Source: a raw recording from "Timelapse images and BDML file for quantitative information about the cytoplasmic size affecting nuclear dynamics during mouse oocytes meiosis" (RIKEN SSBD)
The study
The authors followed mouse oocytes with normal, experimentally halved or doubled cytoplasm through meiosis I by 3D confocal time-lapse, to test whether cytoplasm size matters for the acentrosomal spindle and chromosome alignment.

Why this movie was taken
It is one of several recordings used to track misaligned chromosomes. This live oocyte's cytoplasm size is not recorded, and no genetic change is stated for it. Magenta: chromosomes (H2B-mCherry). Green: kinetochores (2mNeonGreen-CENP-C). The spindle is unlabelled and may be seen side-on, tilted or end-on. Single panel, 53 µm field around the chromosomes, smaller than the cell; 0.133 µm per pixel. 91 frames, listed as 3 min apart (0 to 270 min from the first frame shown), no printed clock. The time of nuclear envelope breakdown is not recorded and only part of meiosis I may be covered. Each frame is a maximum projection of 29 planes 1 µm apart, lightly smoothed and shrunk, with fixed contrast, so depth is lost. The frame order was reversed by analogy with companion series; this is unconfirmed, so the movie may run backwards in time. Whole-field shifts may be microscope re-centring.

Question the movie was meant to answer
How are the chromosomes and their kinetochores arranged during the recording, how do they move, and does any chromosome lie apart from the others?

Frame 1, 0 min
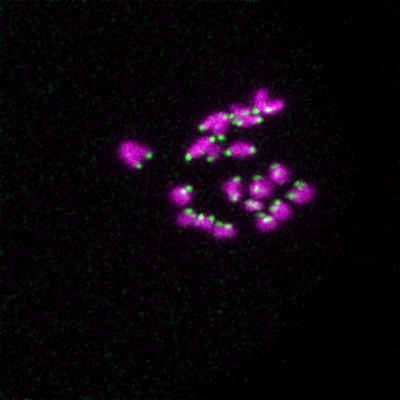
A mouse oocyte in meiosis I carries 20 bivalents, each a pair of homologous chromosomes joined by crossovers and cohesin. H2B-mCherry marks their chromatin, and CENP-C marks the kinetochores, normally one fused sister pair per homolog, that grip microtubules. Mouse oocytes lack centrioles, so many microtubule-organising centres and chromosome-driven nucleation build the spindle. In other work, bivalents first gather in a belt around it, at the rim of the future equator, and are then stretched toward opposite poles as the spindle elongates [PMC12457643]. The study asks whether cytoplasm volume affects this process; here, kinetochore tracking can show whether a bivalent fails to join the others.

The bivalents now look as they do in prometaphase: spread over roughly 20 µm, with no compact plate. Several in one group have CENP-C at opposite ends, about 3–4 µm apart along similar axes, suggesting that homologs are being pulled toward opposite poles. Many in the other group carry both kinetochores on one face, often turned toward the middle of the cluster, as expected if arms are pushed outward around an unseen spindle, though projection can hide separation in depth. One bivalent sits about 8.5–9 µm, centre to centre, from its nearest neighbours, both kinetochores facing them; it is probably not bioriented. It lies roughly in line with the axes of the stretched bivalents, so it may be near or beyond a spindle pole. Whether it is arriving or leaving depends on the unconfirmed time direction.

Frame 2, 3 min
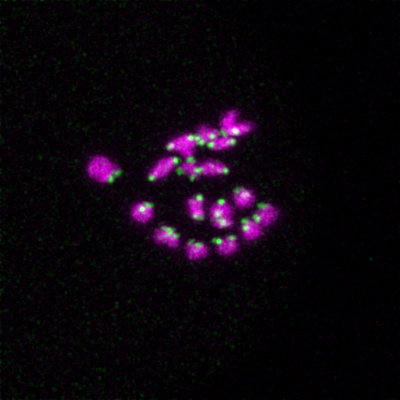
The bivalents keep the same attachment geometry over these 3 minutes and only jostle locally, as expected in prometaphase, when individual kinetochores exchange pushes and pulls without a coordinated move to an equator. All of the chromosomes shift together by about 5 µm, which is probably re-centring or drift of the oocyte rather than congression. Relative to that shift, most move only about 1 µm or less.

Two elongated bivalents keep CENP-C at opposite ends, still about 3.5–4 µm apart, which supports stable tension across their homologs. They draw apart slightly, exposing a bivalent between them whose kinetochores lie across their axis, so it is probably not yet aligned with them. In the other group, many bivalents still turn both kinetochores inward, and two overlap more closely in projection.

The isolated bivalent remains apart, though its gap narrows slightly, to about 8 µm from both nearest neighbours. Its kinetochores still face the cluster and are now closer together in projection. This gives no sign of biorientation, although a tilt could look the same.

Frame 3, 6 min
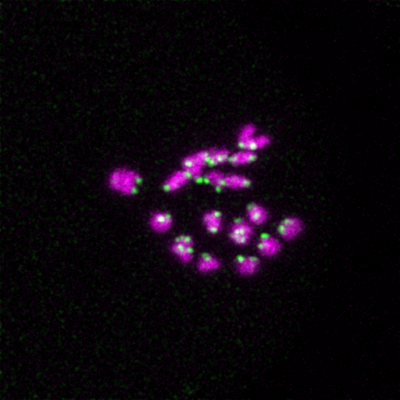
The bivalents are still in a prometaphase tug-of-war, with no net congression: once a further shared shift of about 3 µm is set aside, most move less than 1 µm, each in its own direction. The V-shaped bivalent shows the geometry clearly, with both kinetochores at its inner bend and its arms splayed outward, which fits polar ejection of the arms but doesn't prove it.

The two elongated bivalents stay stretched, though their CENP-C spacing falls to about 3.3 µm, probably brief relaxation or a small tilt. The bivalent between them now lies nearer their axis, so it may be turning toward biorientation, although kinetochores here are hard to assign. In the other group, the two that overlapped separate by about 1 µm, so they were probably only neighbours in projection. Two rounded bodies show about four foci each, suggesting stacked bivalents.

The isolated bivalent's gap to its elongated neighbour narrows to about 7 µm, mainly because that neighbour shifts toward it. Its kinetochores still share one face, so biorientation remains unlikely.

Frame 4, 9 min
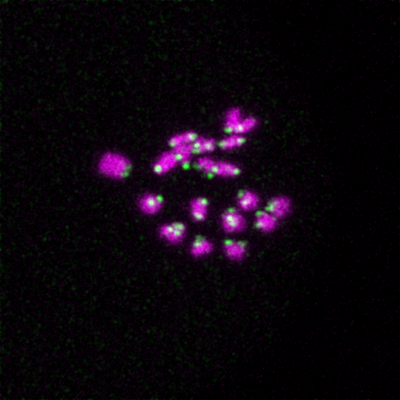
The bivalents still show no net congression. Apart from a shared shift of about 2.5 µm, most move only about 1 µm or less, so local forces on individual kinetochores and arms still dominate. In the group with opposed kinetochores, one bivalent now stands clear of the chromatin beside it, showing CENP-C at both ends about 2.6 µm apart, as expected for a biorienting bivalent. The bivalent between the elongated ones still lies across their axis, with a bright kinetochore protruding from its tip, probably pulled by microtubules. This weakens my suggestion that it was turning into line.

In the other group, two neighbours close from about 3.7 to 2.7 µm and now touch in projection, mainly because one moves. The larger body with about four foci becomes rounder as its foci bunch together, which fits tilting or two bivalents sliding over each other.

The isolated bivalent stays about 7 µm from its nearest neighbour. Its kinetochores, now fainter, still share the face toward the cluster, so it shows neither rescue nor biorientation.

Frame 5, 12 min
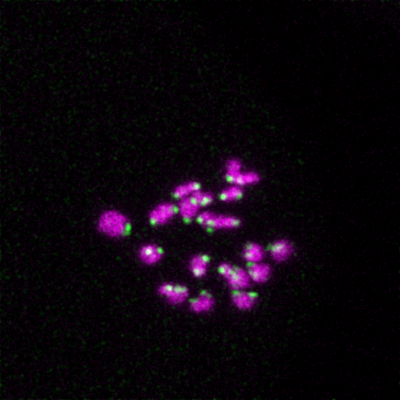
The bivalents are still being pushed and pulled individually in prometaphase, without congressing. After removing a shared shift of about 7 µm, probably re-centring or drift, most move 1 µm or less. The larger rounded body with bunched foci opens out, exposing a smaller chromatin lobe tipped with CENP-C, which strengthens the reading of two stacked bivalents sliding or tilting apart, though one stretching bivalent is possible.

The pair that had touched separates again, from about 2.7 to 4 µm, as one partner moves against a different neighbour. Their contact was therefore transient, with no sign of lasting aggregation.

Among the elongated bivalents, the left one keeps opposed kinetochores about 3.4 µm apart, consistent with sustained tension. The chromatin of the cross-lying bivalent draws away from it, toward its own protruding kinetochore, as if the chromosome body were following a kinetochore pull.

The isolated bivalent stays about 6.5 µm from its nearest neighbours. Its kinetochores are clearer but still share the face toward the cluster, so biorientation remains unlikely.

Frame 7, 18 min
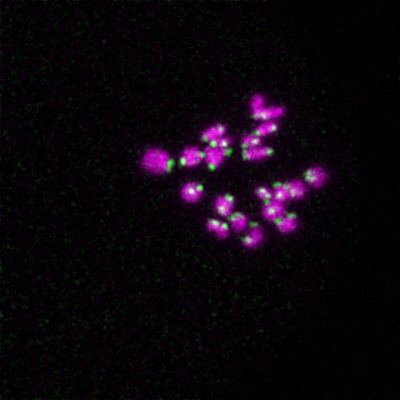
The bivalents remain unaligned in prometaphase, but neighbours slide apart enough for about 20 separate chromatin bodies to be counted, matching a full set of bivalents. The larger body with four foci separates from its CENP-C-tipped lobe, and another crowded body in the same group splits into two, each with its own kinetochores. Stacked bivalents, rather than one stretching, therefore explain both. In the group with opposed kinetochores, the crowded middle also opens: the long body resolves into two bivalents, so its earlier 3.5–4 µm CENP-C spacing may have mixed kinetochores from both.

The whole set also turns counterclockwise by about 10° from 12 to 18 min, on top of a shared shift of nearly 10 µm, so the unseen spindle or the oocyte probably rotates, which may help to bring overlapping bivalents apart in projection. Relative to the set, the isolated bivalent's gap to its elongated neighbour closes from about 7 to 4.5 µm, mostly after 15 min. That neighbour moves toward it while its CENP-C spacing shrinks to about 2.8 µm, probably through tilt or relaxation. The isolated bivalent stays about 6.3 µm from its other neighbour, both kinetochores still facing the cluster, so this isn't clearly a rescue.

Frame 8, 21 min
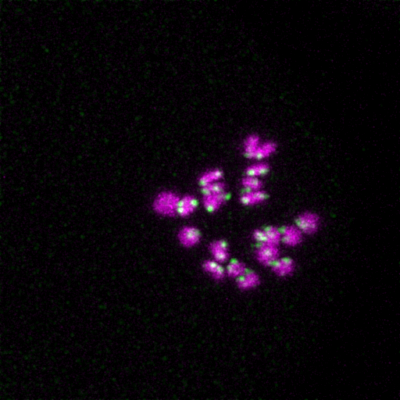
The isolated bivalent now moves toward the others, probably drawn by its kinetochores. Relative to the nearly 6 µm shift shared by the whole set, it advances about 1.7 µm, mostly along the line to its elongated neighbour. Centre spacing drops from about 4.6 to 2.7 µm, so the two touch in projection; the distance to its other neighbour also shrinks, to about 5.3 µm. Unlike the previous approach, the isolated bivalent does most of the moving. Its kinetochores apparently stay on the leading face, as expected for microtubule capture and pulling, but their foci overlap the neighbour's and depth is lost. No focus appears on its far side, so it is approaching without visible biorientation. In reversed time, this would be arms-first departure.

Elsewhere there is still no plate. In the group with inward-facing kinetochores, one bivalent leaves a neighbour and closes on the smallest, continuing the exchange of contacts. The elongated bivalents keep CENP-C near both ends, though some spacings shorten, through relaxation or tilt.

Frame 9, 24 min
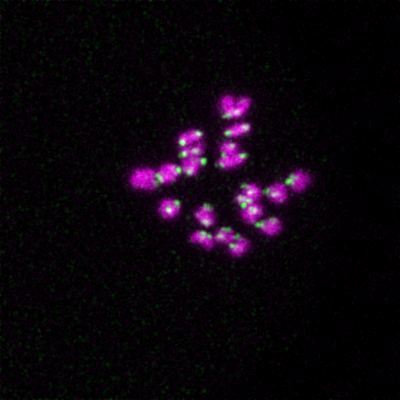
The bivalents turn together again, by roughly 6° counterclockwise, on top of a shared shift of about 5.5 µm. Because both groups keep their layout, the unseen spindle or the whole oocyte probably rotated; this isn't congression.

The isolated bivalent's approach stalls: its centre spacing from the elongated neighbour rises from about 2.7 to 3.3 µm, although they still touch in projection. That neighbour stretches, with CENP-C at its far end now about 2.8 µm from the foci at the contact, up from about 1.9 µm. Renewed tension between its homologs could explain this, but the contact foci may belong to either bivalent. The isolated bivalent still shows no focus on its far side, so biorientation remains unlikely.

In the inward-facing group, several kinetochores protrude toward the interior ahead of their chromatin, as expected if microtubules pull on them. Among the elongated bivalents, a middle one draws away from one neighbour to lie against the other, so local jostling continues without a plate.

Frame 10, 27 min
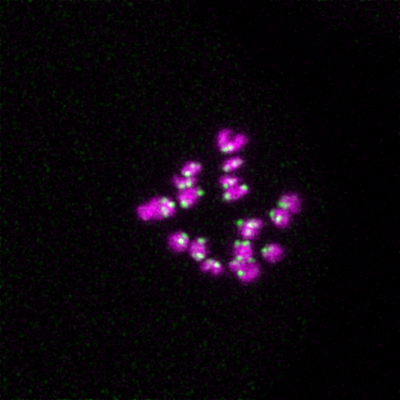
The isolated bivalent and its elongated neighbour close up again, from about 3.3 to 2.2 µm between centres, so the 24 min stall was brief. Both move toward each other after removing the whole set's shift of about 4 µm. Their CENP-C foci now bunch at the neighbour's end, leaving the isolated bivalent's outer chromatin without one, which fits a kinetochore-led approach, probably along microtubules. The neighbour no longer shows clearly opposed kinetochores, so its stretch at 24 min was not sustained, or it has tilted.

The set hardly turns any further, by about 2° at most, so the rotation slows. It narrows by roughly 2 µm, as outlying bivalents shift inward. Early gathering or a tilt could explain this; no plate forms. In the inward-facing group, two pairs close to about 2.3 and 2.8 µm, and one kinetochore protrudes well into the interior, as if pulled by microtubules. CENP-C spacing falls in some elongated bivalents but holds near 2.7 µm in another, so they show no uniform change in tension.

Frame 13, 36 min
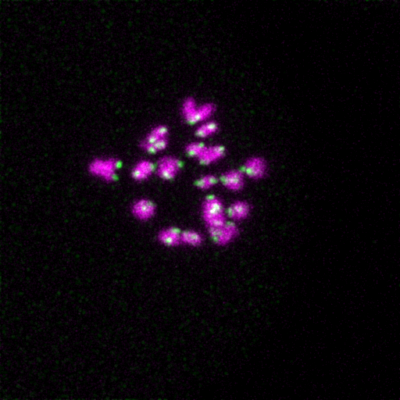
The isolated bivalent loses its contact with the others and drifts back out, so its approach was not a rescue. Its spacing from the elongated neighbour widens from about 2.2 to 5.3 µm, fastest in the first 3 minutes. It moves outward arms first with both kinetochores still facing the cluster, as if arm ejection now outweighs kinetochore pull; in reversed time this would be a kinetochore-led approach. The neighbour again carries CENP-C at both ends, about 2.5 µm apart, so the foci bunched at its end at 27 min included the isolated bivalent's, and its loss of opposed kinetochores was probably only overlap.

In the inward-facing group, a small bivalent emerges from a crowded stack into the gap between the groups. Its kinetochores now sit at opposite ends, roughly along the elongated bivalents' axis, so it is probably biorienting. A bivalent beside it moves inward about 2 µm with its kinetochores leading, as expected from microtubule pulling. There is still no plate.

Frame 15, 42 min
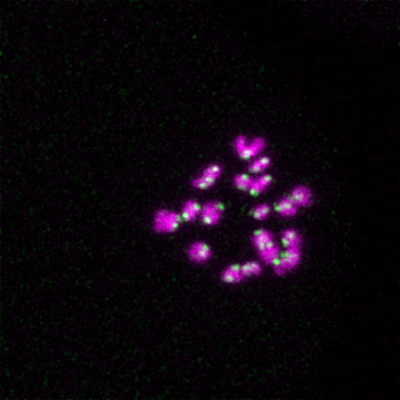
The isolated bivalent returns toward the others, so its retreat at 36 min was temporary and its attachment is still dynamic. It waits until 39 min at about 5.4 µm from its elongated neighbour, then closes to 3.5 µm in one step, doing most of the moving, with both kinetochores leading and reaching the neighbour's end. Such repeated kinetochore-led approaches probably reflect microtubules capturing, losing and recapturing it, and no CENP-C on its outer side suggests biorientation.

The set turns counterclockwise again, by roughly 8°, mostly after 39 min, beyond a shared shift of about 8.5 µm, so the spindle or the oocyte is probably still rotating.

The small bivalent between the groups shows its foci drawing together, from about 2.3 to under 1.5 µm. Either its tension was lost or it tilted, so my reading of it as biorienting is weaker. In the inward-facing group, the crowded stack compacts, then opens into two arms, while the outermost bivalent presses closer to its inner neighbour. No plate forms.

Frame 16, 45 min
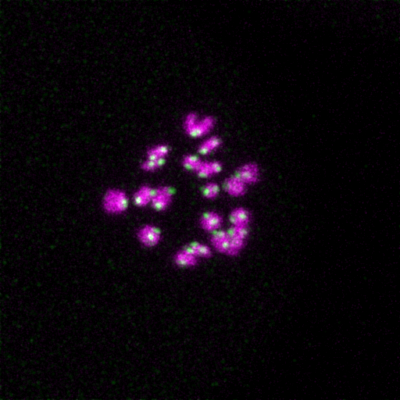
The bivalents still sort themselves by local pushes and pulls, beyond a shared shift of about 7 µm, and crowded neighbours come apart without forming a plate. In the stack, the inner arm splits into two bivalents. The upper one stands clear with its own CENP-C foci, while the lower presses against the outer arm, so the arm was two stacked bivalents being moved independently. In the left elongated body, a fourth focus resolves beside the other three, exposing two bivalents. One lies across the other, which supports my 18 min caution that kinetochores there had been mixed.

The isolated bivalent stays nearly still relative to the set, its kinetochores facing the cluster. Its contact reopens, centre spacing rising slightly from about 3.5 to 3.8 µm, mainly because the neighbour shifts inward against the next bivalent. Its approach has therefore stalled without visible biorientation. The small bivalent between the groups still keeps its foci under 1.5 µm apart, giving no sign of renewed stretch.

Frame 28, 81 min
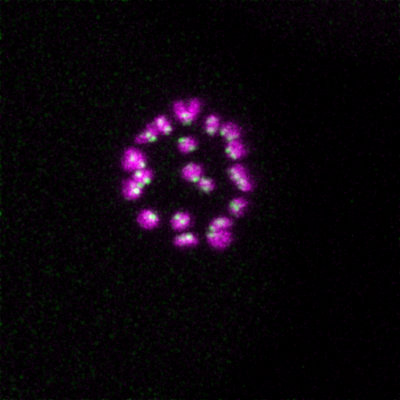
The bivalents now gather into a ring about 18–20 µm across. This resembles the prometaphase belt known in other mouse oocytes, where chromosomes collect at the rim of the future equator [PMC12457643], although a hollow plate seen end-on would look the same. Most rim bivalents, including the V-shaped one, turn their CENP-C inward, as expected if microtubules hold the kinetochores while arms are pushed out. At least three bivalents remain inside the ring.

The formerly isolated bivalent joins this rim, so its stall at 45 min was temporary. It closes on its neighbour by 57 min, then slides along the margin, and now lies about 2.7 µm from that neighbour, kinetochores still inward. It is incorporated but not visibly bioriented.

The ring opens mainly from 63 to 69 min, as the two groups lose their separation. Three inner bivalents, roughly parallel with CENP-C near both ends until 66 min, then show closer or overlapping foci. By 72 min, where pairs can still be resolved, their shared axis points in a quite different direction while the layout persists, as expected of a spindle tilting through end-on and hiding homolog separation in depth, though lost tension is possible. In reversed time, the belt would be dispersing.

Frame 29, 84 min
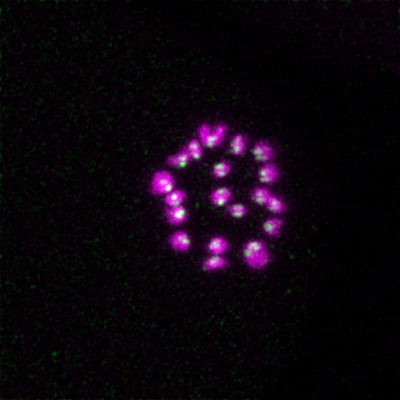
The bivalents hold the prometaphase belt, with rim kinetochores still mostly facing inward, so the forces that keep arms out and kinetochores in probably persist. Beyond a shared shift of about 5 µm, probably re-centring or drift, most move under 1 µm, and none lies apart from the set.

The belt's elongated body opens into two bivalents about 2.2 µm apart, with separate CENP-C foci, bringing the visible count to about 20, a full set. Their separation also shows that close neighbours on the belt can still move independently. Elsewhere on the rim, one bivalent moves inward by about 1.7 µm, while an overlapping pair compacts further in projection.

Inside the ring, two bivalents that had touched now separate. All three inner bivalents show paired CENP-C foci along similar axes, about 1–1.5 µm apart. This fits homologs oriented along a common, strongly tilted spindle axis, and slightly weakens the lost-tension alternative from 81 min, though depth is unresolved.

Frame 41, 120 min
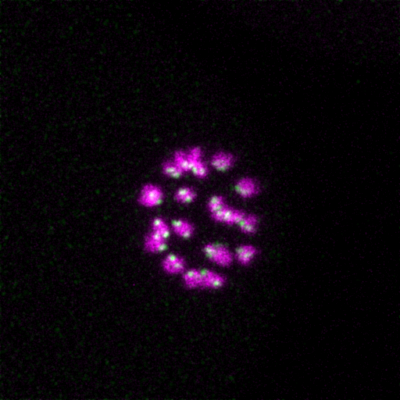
The bivalents are opening up the belt's hollow arrangement, with some entering the interior as inner ones move out. None lies far apart. A rim bivalent beside the V-shaped one moves inside by 108 min, and two neighbours on the opposite flank shift inward to form a chain with the upper inner bivalent, which had first touched and then left another rim bivalent. The lower inner bivalents spread from about 2.8 to 5 µm apart, ending near opposite rims. The set narrows by roughly 2 µm across, so the belt may be starting to fill in toward a plate seen nearly end-on, though tilt could also bring rim bivalents inward in projection. The once-isolated bivalent keeps its place on the rim but loses contact with its neighbours, ending about 4.4 µm from the nearest; its kinetochores stay close together, about 1.2 µm, so it gives no clear sign of biorientation.

The pair that compacted at 84 min separates by 96–102 min, each partner taking different neighbours, so that contact was transient. At 120 min only one or two bivalents show CENP-C foci about 2 µm apart; most pairs stay near 1 µm, much as before. Homolog stretch may be starting to show, or the spindle may be slightly less end-on. Many rim kinetochores still face inward, so biorientation of the whole set isn't shown.

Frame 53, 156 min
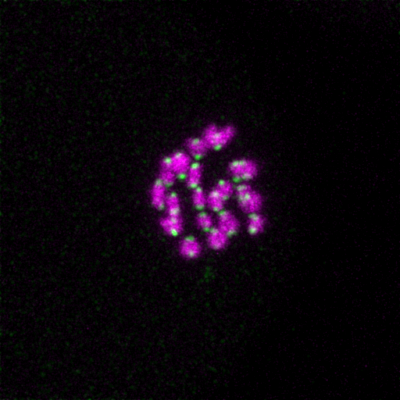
The bivalents fill in the belt, and at least nine now show CENP-C at opposite ends along a roughly shared axis, about 2–3.3 µm apart. This is the clearest sign so far that many are bioriented, with homologs pulled toward opposite spindle poles. The once-isolated bivalent, now the bright one on the rim, shows the change best: its foci open from about 1.3 to 2.7 µm, one at its outer end and one facing the interior, so it too now looks bioriented.

The shared axis becomes most obvious after 144 min, while the set shortens along it from about 20 to 18 µm. A spindle tilting partway toward side-on would explain both, though greater tension may add to the separation. A flat plate turned fully side-on would be much thinner, so the bivalents are either in an oblique plate or still unaligned. Stretched bivalents lie mainly inside and along one flank; in other mouse oocytes, those in the inner equator stretch earlier than those at its outer edge [PMC12457643].

Exchange continues: one bivalent leaves the V-shaped one's cluster for the interior by 144 min, as an inner one joins the rim. None lies far apart. The V-shaped bivalent still turns its kinetochores inward, so biorientation may be incomplete.

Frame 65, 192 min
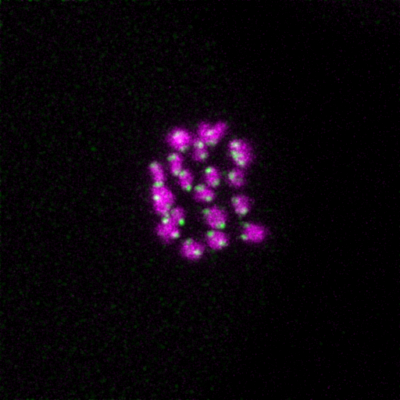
The bivalents keep exchanging places within an open belt, and none is clearly isolated. Beyond shared shifts that are probably re-centring, CENP-C spacing in several inner bivalents shortens to about 1.7 µm by 174 min as the ring hollows, then recovers to about 2-2.6 µm by 192 min. The spindle probably tilts back toward end-on and then partly away again, which weakens any reading of the 156 min spacing as steadily rising tension. Many bivalents still share an axis, but its direction has changed since 156 min while their layout largely persists, as expected when a nearly end-on spindle wobbles. Their parallel homologs support biorientation of much of the set.

A small inner bivalent slides outward to join the rim by 186 min. A large one at a corner of the ring, distinct since 162 min, sits about 4 µm from its nearest neighbour, arms outward and both kinetochores inward. It may be poorly aligned, though depth could hide its biorientation. The V-shaped bivalent also keeps its kinetochores inward.

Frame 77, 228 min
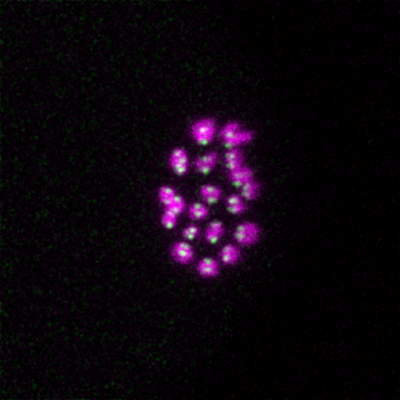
The bivalents still sit in a disc-like belt, and their kinetochore pairs now look nearly end-on. CENP-C spacing shortens from about 2–2.6 µm to about 1 µm or less by 210–216 min, as the shared axis swings and the foci begin to overlap, then reopens to about 1–2 µm by 228 min. The set also lengthens along the earlier shared axis, from about 18.5 to 21 µm. Both changes fit the spindle tipping back toward end-on better than a loss of tension in all bivalents, though depth is hidden.

The corner bivalent moves in against its neighbour by 198 min, then separates by 216 min, and the neighbour shifts into the interior by 222 min. Its kinetochores still face inward, so contact brought no visible biorientation; at about 3.6 µm from its nearest neighbour, it remains at the rim rather than isolated. The once-isolated bivalent now forms one tip of the elongated set, next to the V-shaped one and about 3.9 µm from its nearest neighbour, so it too is peripheral rather than apart. Two bivalents on the opposite flank close from about 3 µm at 210 min to overlapping, showing that local movements continue.

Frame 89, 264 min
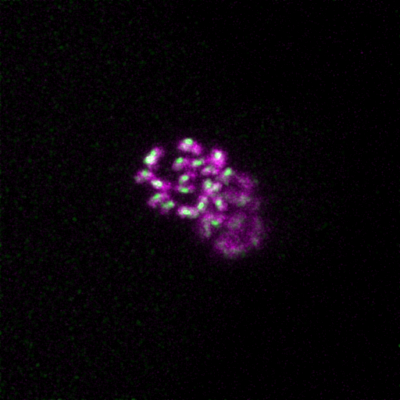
The oocyte enters anaphase I: its bivalents split into homologs, and two chromosome sets move apart. From 237 min CENP-C spacing reopens to about 1.3–1.7 µm along a clearly shared axis, so the spindle tips partly away from end-on and many bivalents look bioriented just before division. They remain whole at 249 min, then by 252 min give way almost together to many smaller bodies, with about 39 CENP-C foci resolved, close to the 40 homologs expected. The once-isolated bivalent, at the tip of the set and about 4.4 µm from its nearest neighbour, appears to split with the rest. In other work, separase cuts arm cohesin in meiosis I while Sgo2-PP2A protects centromeric cohesin and keeps sisters joined [PMC12436617], which probably underlies this abrupt release.

By 258 min the homologs form two overlapping discs, and by 264 min the sets' centres lie about 7.5–8 µm apart in projection. One stays sharp, with single chromosomes resolved; the other looks dim and blurred, probably because it lies deeper. Separation largely in depth supports the nearly end-on spindle reading. No clear straggler appears, though overlap could hide one.

Because homologs don't rejoin, this settles the time direction as forward. Rim bivalents I called possibly unaligned from inward-facing kinetochores were probably bioriented by now, their poleward separation hidden in depth.

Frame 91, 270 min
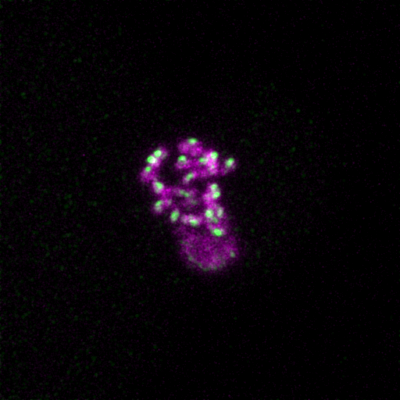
The oocyte continues anaphase I, drawing its two homolog sets apart without a visible straggler. The sets' centres lie about 8.5–9 µm apart, only slightly farther than at 264 min, though movement in depth is hidden. The deeper set swings progressively out from behind the sharper set's flank, turning the line between them clockwise by roughly 30–35°. The sharper set shows no matching turn in its layout, so the spindle axis is probably pivoting in depth.

In the sharper set, several chromosomes on the flank farthest from the other set carry CENP-C at their outer edge, about 0.3–0.5 µm ahead of their chromatin, as expected when kinetochores lead toward a pole and arms trail. Elsewhere in the set the foci lie over their chromatin or point other ways, which fits a pole tilted toward or away from the viewer. About 20 foci can be counted there, which fits one homolog from each bivalent, but overlap prevents proof of equal segregation. The deeper set narrows to about 8 µm, probably through gathering or tilt, and its chromosomes blur together. Its weaker CENP-C probably reflects depth rather than kinetochore loss. One homolog of the once-isolated bivalent is probably the sharper set's outermost chromosome, with its kinetochore leading; its partner can't be followed, and polar body formation can't be judged.

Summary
The oocyte moves from prometaphase to anaphase I. Microtubules probably pull on kinetochores while arms are pushed outward, and repeated attachment correction would let homologs face opposite poles. From 0 to 45 min, about 20 bivalents, a full set, jostle in two loose groups, some with CENP-C at opposite ends, while one lies apart. It approaches by 27 min, retreats by 36 min, returns at 42 min, then joins its neighbour by 57 min. By 81 min the bivalents form a ring about 18–20 µm across, either a prometaphase belt or a hollow plate seen end-on, which partly fills and reopens as they exchange places. At 156 min, at least nine, including the once-isolated one, show opposed kinetochores along a shared axis. Their spacing then shortens and recovers repeatedly, better explained by a wobbling, nearly end-on spindle than by lost tension. Bivalents are whole at 249 min and split almost together by 252 min, as expected when separase cuts arm cohesin, and by 270 min two homolog sets lie 8.5–9 µm apart in projection. Because separated homologs don't rejoin, time runs forward.

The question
The movie answers this partly. It clearly shows one bivalent apart at 0–18 min, about 8.5–9 µm from its nearest neighbours at first, with kinetochores facing them. It approaches and retreats before joining the rim. It can be followed there until anaphase, kinetochores about 2.7 µm apart by 156 min, as the outermost bivalent at one tip by 249 min but never again more than about 4.5 µm from a neighbour. The corner bivalent seen at 192–228 min stands out but stays at the rim. Arrangement changes from two groups (0–42 min) to a ring (81–120 min), then two homolog sets (258–270 min). Movements are mostly local, about 1 µm or less per 3 min, with occasional larger steps. Projection and spindle tilt leave true plate alignment, biorientation of every bivalent and equal segregation unresolved. No straggler is visible, but overlap could hide one. One oocyte of unrecorded cytoplasm size cannot test the size effect.

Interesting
1. The isolated bivalent lies roughly in line with the stretched bivalents' axes and alternates kinetochore-led approach with arms-first retreat. It may sit near or beyond a spindle pole, where ejection forces would push its arms outward; in mitosis, such polar chromosomes align late [PMC9101661]. It is larger than most here, but in another oocyte of the set (L6) an average-sized bivalent also lies 8–12 µm out for about an hour, kinetochores facing the cluster, and then rejoins, so size alone is unlikely to explain it. The movements are fairly certain; the cause is a guess. Imaging microtubules and poles and reducing the chromokinesin Kid would test it.

2. The bivalents stay in a broad, partly hollow disc until 249 min, yet split almost together. Rim bivalents often turn both kinetochores inward while inner ones look stretched; in other mouse oocytes, inner bivalents also stretch earlier than outer ones [PMC12457643]. A broad disc evidently does not block anaphase here. I am moderately confident of the disc, less of the cause, because depth is lost. Three-dimensional kinetochore tracking with a spindle label would test this.

3. At 270 min the deeper homolog set spans about 8 µm, while the other remains about 12–13 µm across with open gaps. One pole may gather chromosomes more tightly, perhaps the one nearer the cortex. Confidence is low, since tilt and blur could produce the difference. Measuring both sets in 3D with cortex and pole labels, in several oocytes, would decide.

